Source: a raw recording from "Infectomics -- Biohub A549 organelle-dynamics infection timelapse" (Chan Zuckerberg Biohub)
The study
Live A549 human lung adenocarcinoma cells carrying fluorescent reporters are imaged in 3D over time on Mantis, a combined label-free and light-sheet microscope. With this marker pair, 81 fields were filmed in each of three wells: uninfected (B2), dengue virus at MOI 5 (B3) and Zika virus at MOI 5 (B4).

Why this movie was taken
It is one field of the dengue well, not chosen for what it shows. Left panel: fluorescence, green = CAAX-mScarlet (plasma membrane), magenta = H2B-IFP (nucleus). Right panel: label-free phase of the same field, one plane. 0.260 µm per pixel; 11 frames, 120 min apart, from 5 to 25 h after infection, taking the archive's 'hours post perturbation' as the first frame. Virus was added before filming. No channel reports which cells are infected. Fluorescence is a projection that may not span the whole cell depth, shown with gamma 0.7 and fixed contrast; the brightest parts can saturate. Bleaching, drift and focus are not corrected. Fields of one well can overlap, so they are not independent replicates.

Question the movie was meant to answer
How, if at all, do the shape, membrane, nuclei and number of cells in a dengue-exposed well change over this period, compared with uninfected and Zika-exposed wells?

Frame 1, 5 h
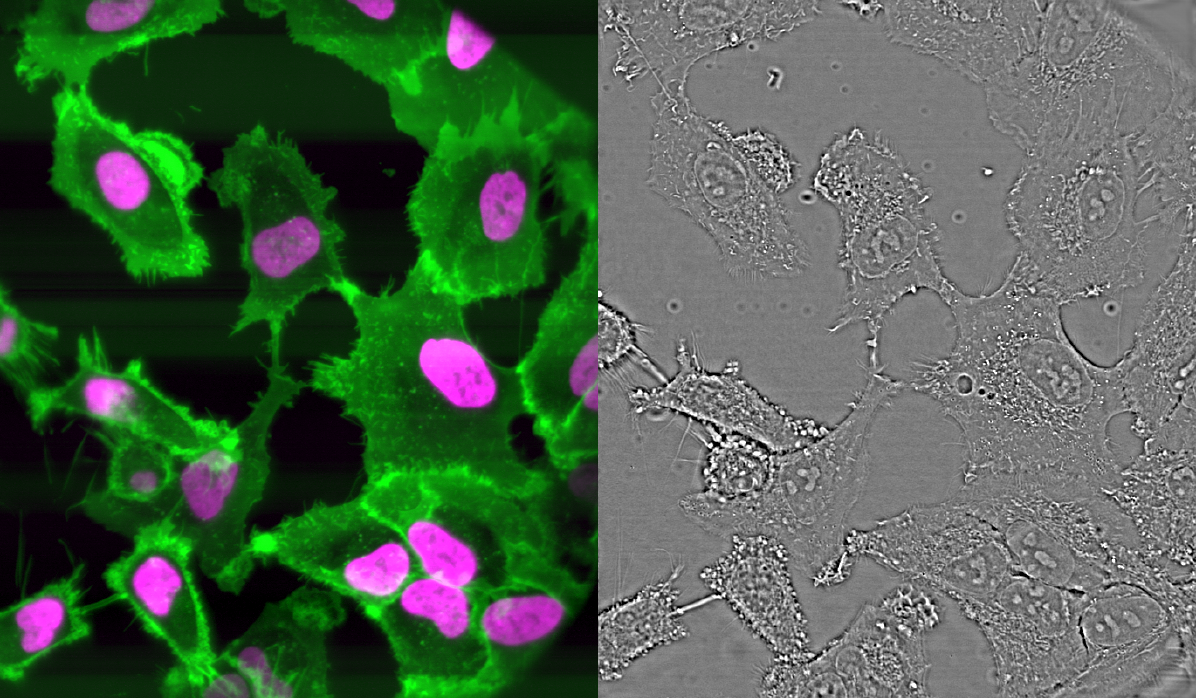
These are A549 cells, a lung adenocarcinoma line that spreads and crawls as single cells or joins into loose epithelial sheets. The lipid-anchored CAAX reporter marks plasma membrane and some internal membrane, while H2B marks chromatin, so together they report cell edges, contacts, division and nuclear collapse. Dengue virus is known to enter by endocytosis, release its RNA from acidified endosomes, and translate and copy it on remodelled ER. None of that is labelled here. The experiment asks whether infection, or the cell's response to it, eventually alters shape, adhesion, nuclei or number.

At 5 h the culture is subconfluent and mostly well attached. Broad, thin cells carry spiky, filopodia-rich margins and membrane ruffles, some cells stay linked by thin processes, and a cluster of closely apposed cells shares membrane-rich borders. Nearly all nuclei are in interphase, with smooth outlines and prominent nucleoli in phase; I see no mitotic figure. Cells at lower left are narrower and more granular, and one small, rounded cell has a small, dim nucleus, so it may be stressed, dying or poorly attached. In other work new dengue virions typically appear after about 12 h or later, so these differences probably reflect ordinary variation, though early infection cannot be excluded.

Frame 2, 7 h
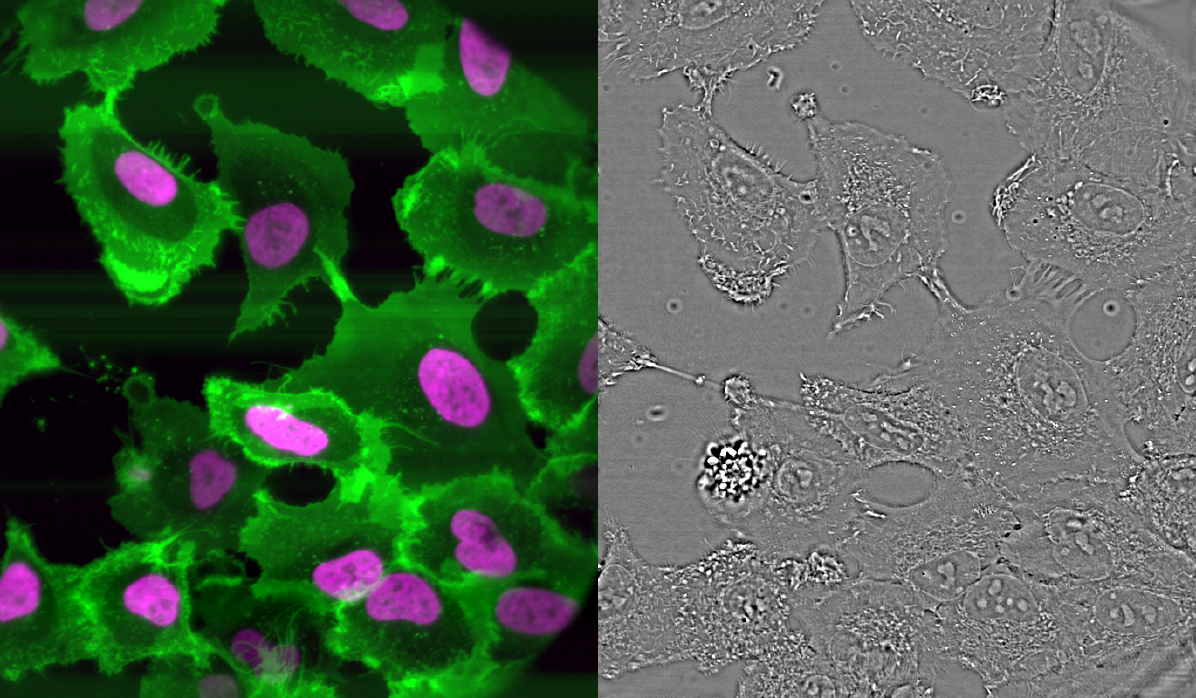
Motility and spreading dominate this interval: the cells are moving into closer contact, with no sign of a culture-wide toxic response. The narrow cell at left with the bright nucleus has probably crawled tens of micrometres to lie against the large central cell. Membrane specks remain along its former path, as expected when a retracting rear leaves adhesive remnants. Its dim neighbour has lost the thin process to the cell above and spread the other way. The cell at upper left has moved its thick ruffle to the opposite end, so its protrusive actin machinery has probably repolarised.

The narrow, granular cells at lower left have flattened and now touch, so their earlier shape was probably incomplete spreading rather than injury. The small rounded cell, by contrast, has become a refractile, heavily blebbed body with little H2B or membrane signal, making death likely, perhaps by apoptosis. One early loss cannot be attributed to dengue. The other nuclei remain in interphase, though one in the cluster is now deeply indented, perhaps squeezed by its neighbours.

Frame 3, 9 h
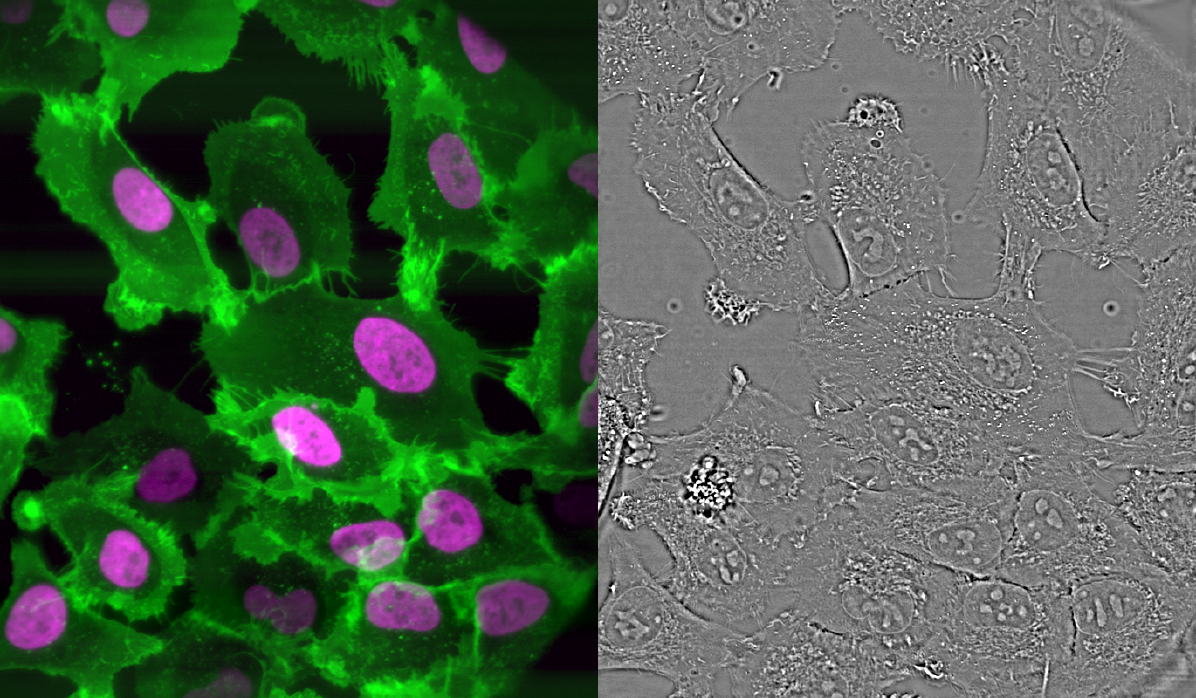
The culture is still joining into a loose sheet, and most cells remain motile and well attached. The large central cell has extended its lamella toward the upper-left pair. Thin threads link it to the dim cell above, whose long tail has retracted. Below it, the gap beside the brightly H2B-labelled cell has nearly closed, so protruding margins are probably meeting and forming adhesions.

The dim neighbour has spread to the narrow, granular cells noted earlier, which remain flat. Membrane specks persist on the substrate it and others vacated, supporting adhesive remnants. The blebbed body remains refractile but no longer has a clear H2B or membrane signal, as expected if it is dead and leaking, though it may lie outside the projected depth.

The deeply indented nucleus is now rounder, so that deformation was reversible. CAAX patches beside or over several nuclei may be Golgi or recycling membrane; they were partly present before and do not identify infection. I see no mitosis or clear new death.

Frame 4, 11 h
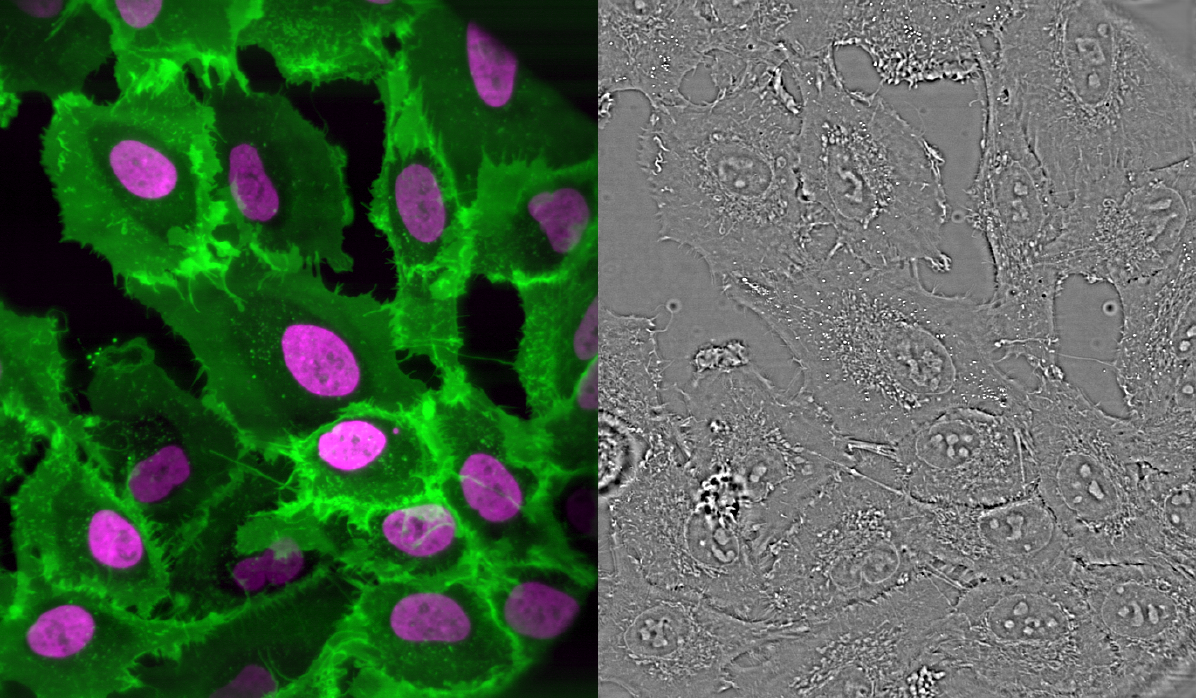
The cells keep closing gaps into a loose sheet by sliding and repolarising, so motility and adhesion appear intact at 11 h. The upper-left cell has shortened and broadened, and its former gap with the dim cell beside it is now largely a ruffled, membrane-rich border with filopodia. The dim cell's nucleus has become narrower and indented, probably from traction or compression as the cell changed shape. The large central cell's nucleus has moved toward this pair as its lamella spread beneath them. The upper-right cell has instead narrowed and lengthened.

The dim left-hand cell has formed a curled ruffle facing the membrane specks, which suggests active actin there. The brightly H2B-labelled cell is more compact; a tiny H2B-positive body near its nucleus, already visible at 9 h, may be a micronucleus.

The blebbed remnant persists. A rounded, out-of-focus object at the left edge cannot be classified. I see no mitosis or clear new death, and nothing that distinguishes infection from ordinary behaviour.

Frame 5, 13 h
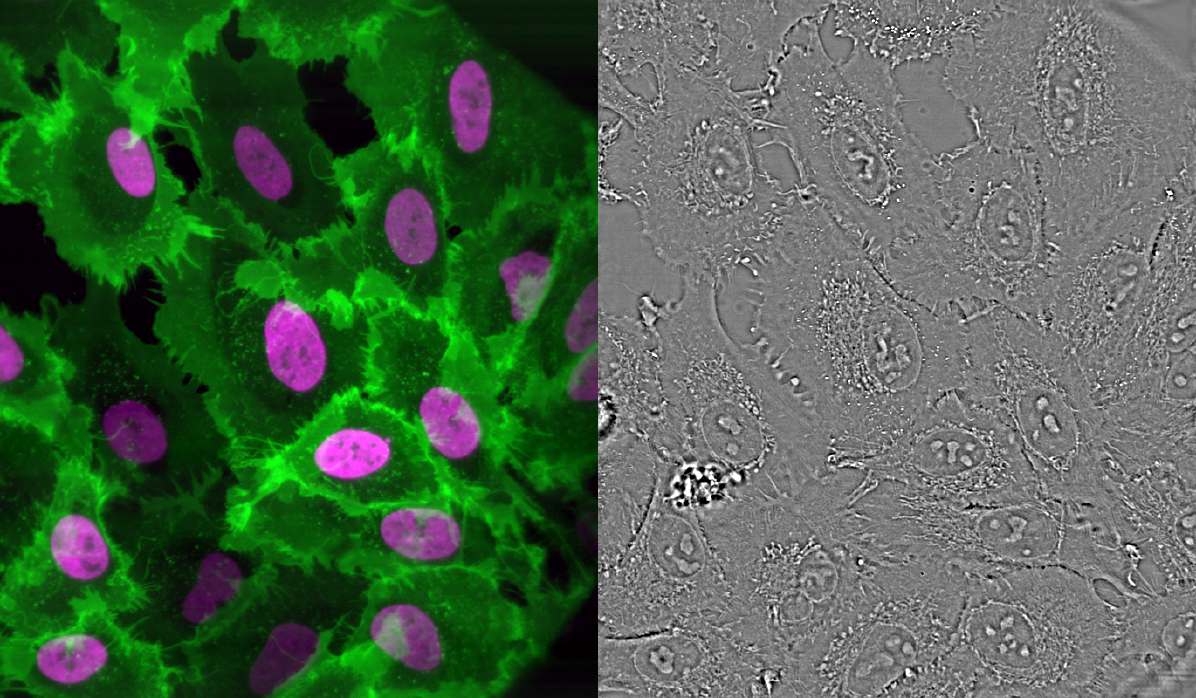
The cells fill most of the remaining central gaps, by spreading rather than division. The upper-right cell, narrow at 11 h, has broadened and joined its neighbours. Beside it, ruffles and filopodia extend over the large central cell and reach its nucleus, so at least some CAAX patches over nuclei are probably overlapping membrane, not Golgi or recycling membrane as I suggested earlier. The central cell and the dim left-hand cell have spread toward each other, leaving small holes between their serrated margins. The latter's curled ruffle is gone, probably absorbed into the advancing edge.

Contacts still remodel: the upper-left cell has partly separated from its dim neighbour, with strands bridging the new openings. That neighbour's nucleus has regained a smoother oval outline, so its indentation was reversible. The H2B-positive body now abuts its nucleus, still consistent with a micronucleus.

The refractile debris persists, but I see no mitosis or new death. At 13 h dengue could already be releasing virions, yet spreading and adhesion remain intact.

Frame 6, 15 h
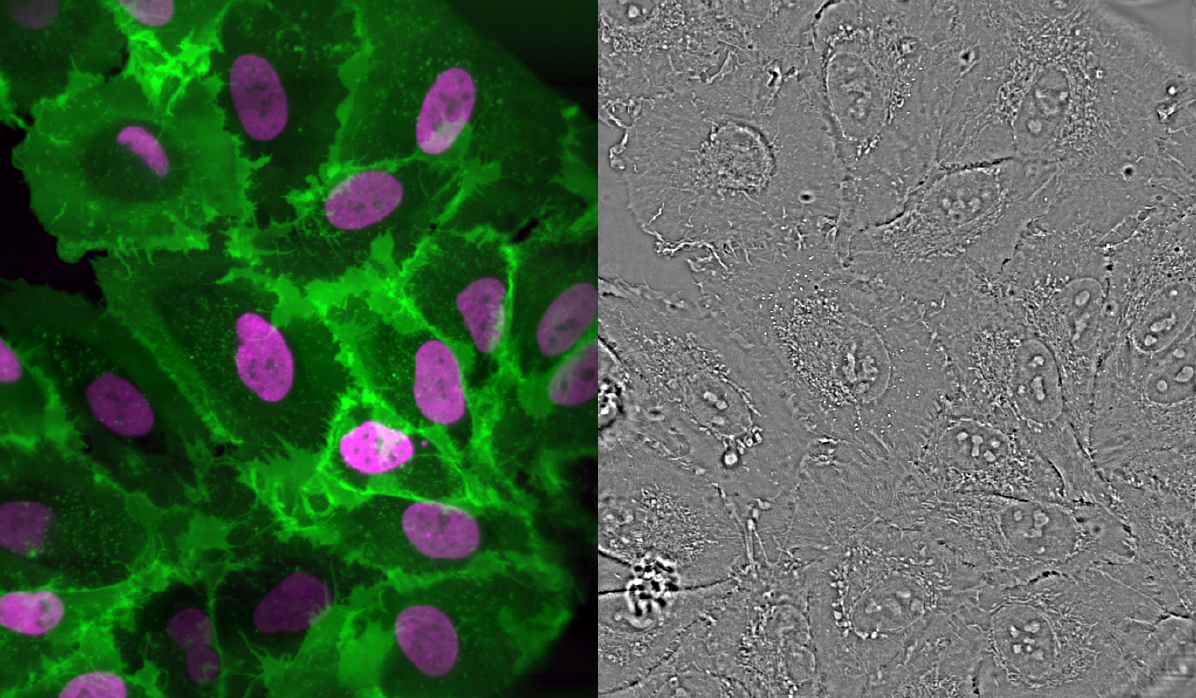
Gap closure is now nearly complete in the centre, where the large central cell and the dim left-hand cell have replaced their holes and serrated edges with a long, almost continuous membrane-rich boundary. Adhesion and spreading are still working at 15 h.

The upper-left cell has flattened into a broad fan and resealed with its neighbour. Its H2B signal has changed from an oval to a small crescent beside granular, organelle-rich cytoplasm in phase, and the total signal has fallen to roughly 40% of its 13 h value. Indentation alone would keep the chromatin signal, so part of the nucleus probably lies outside the projected depth, perhaps tilted or pushed aside as crowded organelles or the cytoskeleton rearrange. In other work dengue and Zika gather ER replication compartments beside the nucleus (PMC10754076), but nothing here shows that this is the cause; earlier indentations reversed, and early nuclear collapse is also possible. The central nucleus has gained a milder notch.

The tiny H2B-positive body is again separate from the bright nucleus, still consistent with a micronucleus. The debris has shifted downward roughly with a lower-left cell, perhaps carried on its surface. I see no mitosis or clear new death.

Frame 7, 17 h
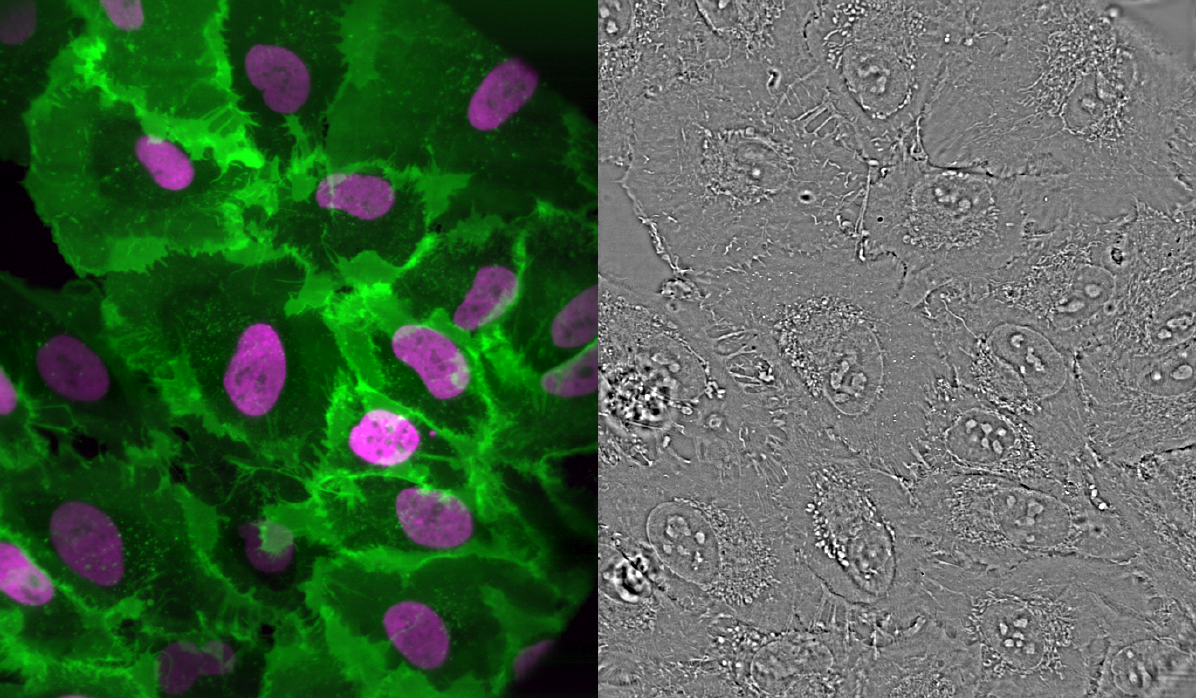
The upper-left cell's H2B signal has returned from a crescent to a smooth oval, with nucleoli visible in phase, which rules out early nuclear collapse. Much of its total H2B signal has come back too, so the nucleus has probably moved back into the imaged depth as the surrounding organelles and cytoskeleton rearranged, rather than losing and regaining chromatin. The large central nucleus has lost its notch, while its right-hand neighbour in the cluster has become bean-shaped. Nuclei here seem to yield and recover as forces shift, so shape alone is a poor sign of infection.

Contacts are turning over too. The upper-left cell has drawn its border with its dim neighbour into folded ruffles and taut strands, and the long boundary below the central cell has become serrated again, with small holes: partial separation, not detachment. A lower-left cell has crawled inward.

A dark, granular body has come over the dim left-hand cell, probably from the left edge. Without clear H2B signal it is probably debris or a dead cell, but I did not see it die. I see no mitosis.

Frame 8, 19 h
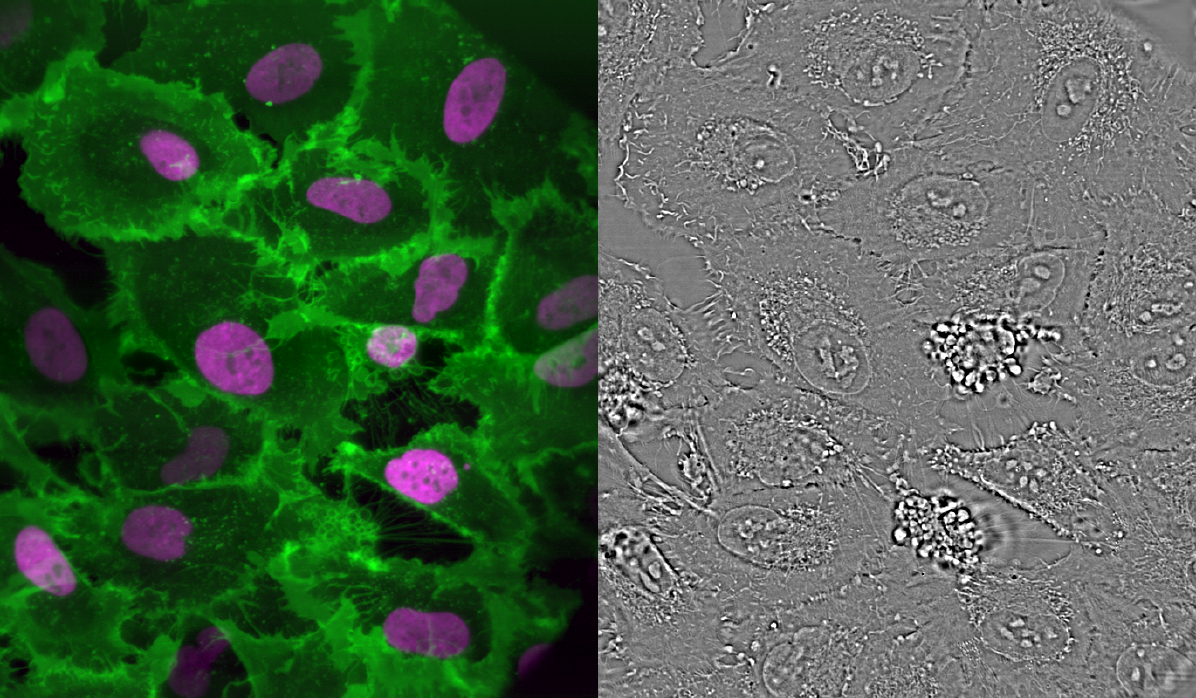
Two neighbouring cells in the cluster appear to have died within this two-hour interval, the first deaths of attached cells seen here. Both have contracted into refractile masses of blebs, leaving bare substrate crossed by retraction fibres where they had been spread. By position, the upper one is the cell with the bean-shaped nucleus at 17 h; its nucleus is now small and rounded. The lower was probably the cell beneath the brightly H2B-labelled one, and its mass has no clear H2B, so its chromatin may have been lost or lie outside the projection. Apoptosis, with actomyosin-driven blebbing, is likely, though nothing here reports caspases or membrane leakage.

The brightly labelled cell survives between them, still carrying its putative micronucleus, with a taut edge across the lower gap. Most others remain spread, so this is local loss. The timing would fit dengue-induced death, but stress or phototoxicity could also cause it; the control wells are needed. I see no mitosis.

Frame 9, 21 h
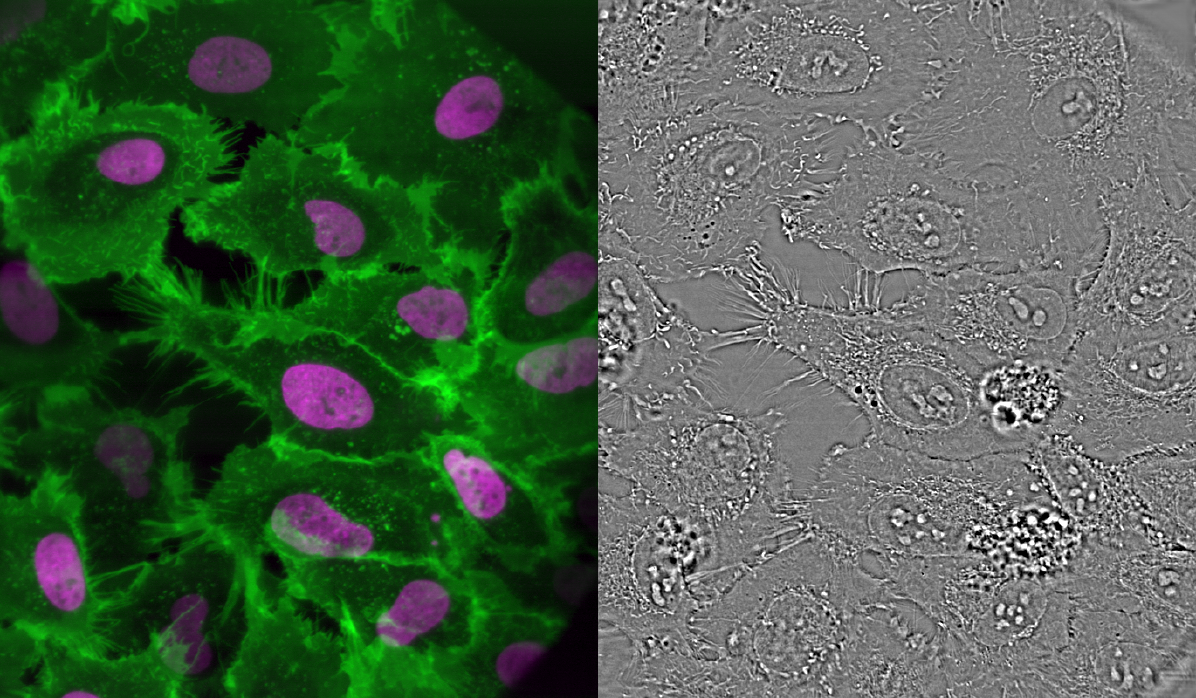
The survivors have closed the space left by the two deaths within about two hours, and they did it by crawling. The large central cell has moved its nucleus roughly 25 µm toward the upper dead cell and now occupies its former territory. A lower-left cell has probably migrated into the lower gap in the same way, its nucleus covering about 40 µm. Losing a neighbour frees a cell edge, which probably lets Rac- and actin-driven protrusion advance there.

The cost is new bare substrate behind them, where trailing margins have drawn out fans of retraction fibres and broken the earlier central contacts. Another dim cell, which had moved up from the lower centre, is left beside this gap with its faint nucleus still lobed, while the dim left-hand cell has drawn back to the field edge.

Both corpses remain as compact refractile masses, probably on top of living cells, and the upper one no longer shows H2B. Two tiny H2B-positive bodies now lie near the lower corpse, as expected of chromatin fragments from it. The putative micronucleus is separate from these and still abuts the brightly labelled nucleus. I see no mitosis or new death.

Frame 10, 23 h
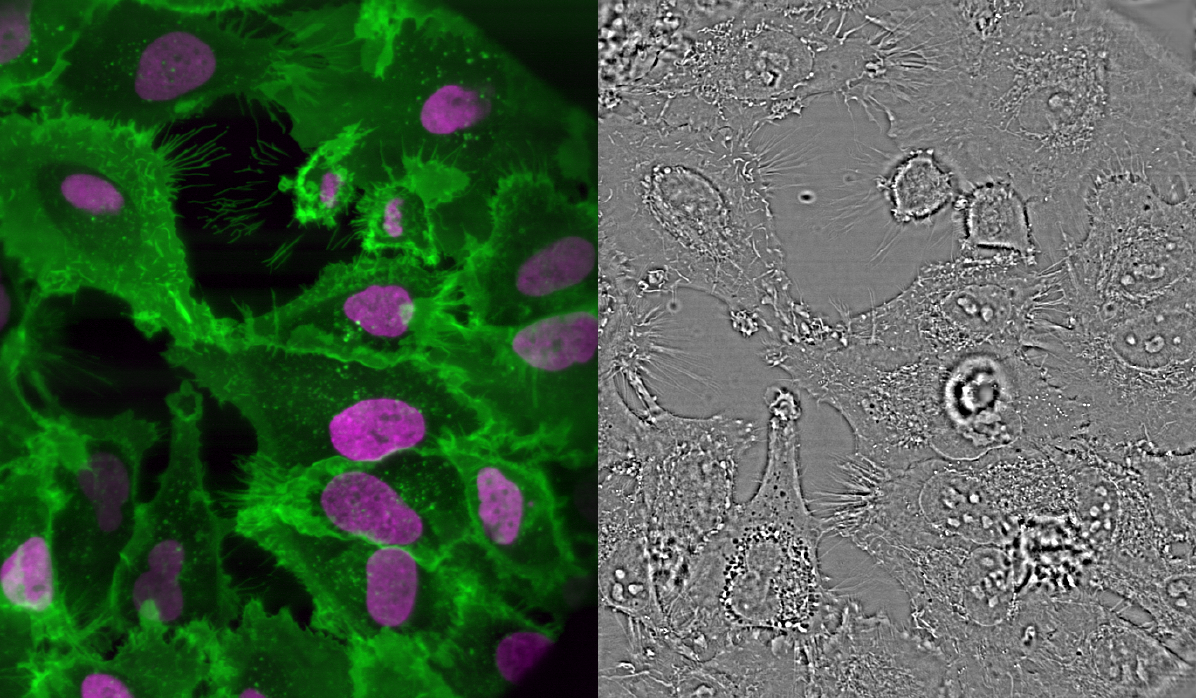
The cell that began at upper right and later crawled inward, below the upper-left cell's dim neighbour, has almost certainly divided, the first mitosis seen here. Two small, compact cells now stand near its former place, each with a short, dense H2B bar, the bars about 18 µm apart. They lie roughly parallel and across the line joining the cells, as expected of late anaphase or telophase chromatin. Paired deaths are less likely, because neither cell is fragmenting or heavily blebbed, and the dim neighbour still has its own interphase nucleus. Rounding for mitosis pulls a spread cell off its substrate, which explains the new gap, strewn with retraction fibres. At least this cell could still complete chromosome segregation, but its infection status is unknown.

The upper-left cell has extended along that gap to touch the central cell's tip. A lower-left cell with a bilobed nucleus has sent a narrow process into the other gap, and dark compartments up to about 2 µm across crowd its nucleus. They are dark in phase where nucleoli are bright, which favours fluid-filled vacuoles over lipid droplets. The upper corpse has probably shrunk to a smaller refractile body, while the lower persists. I see no new death.

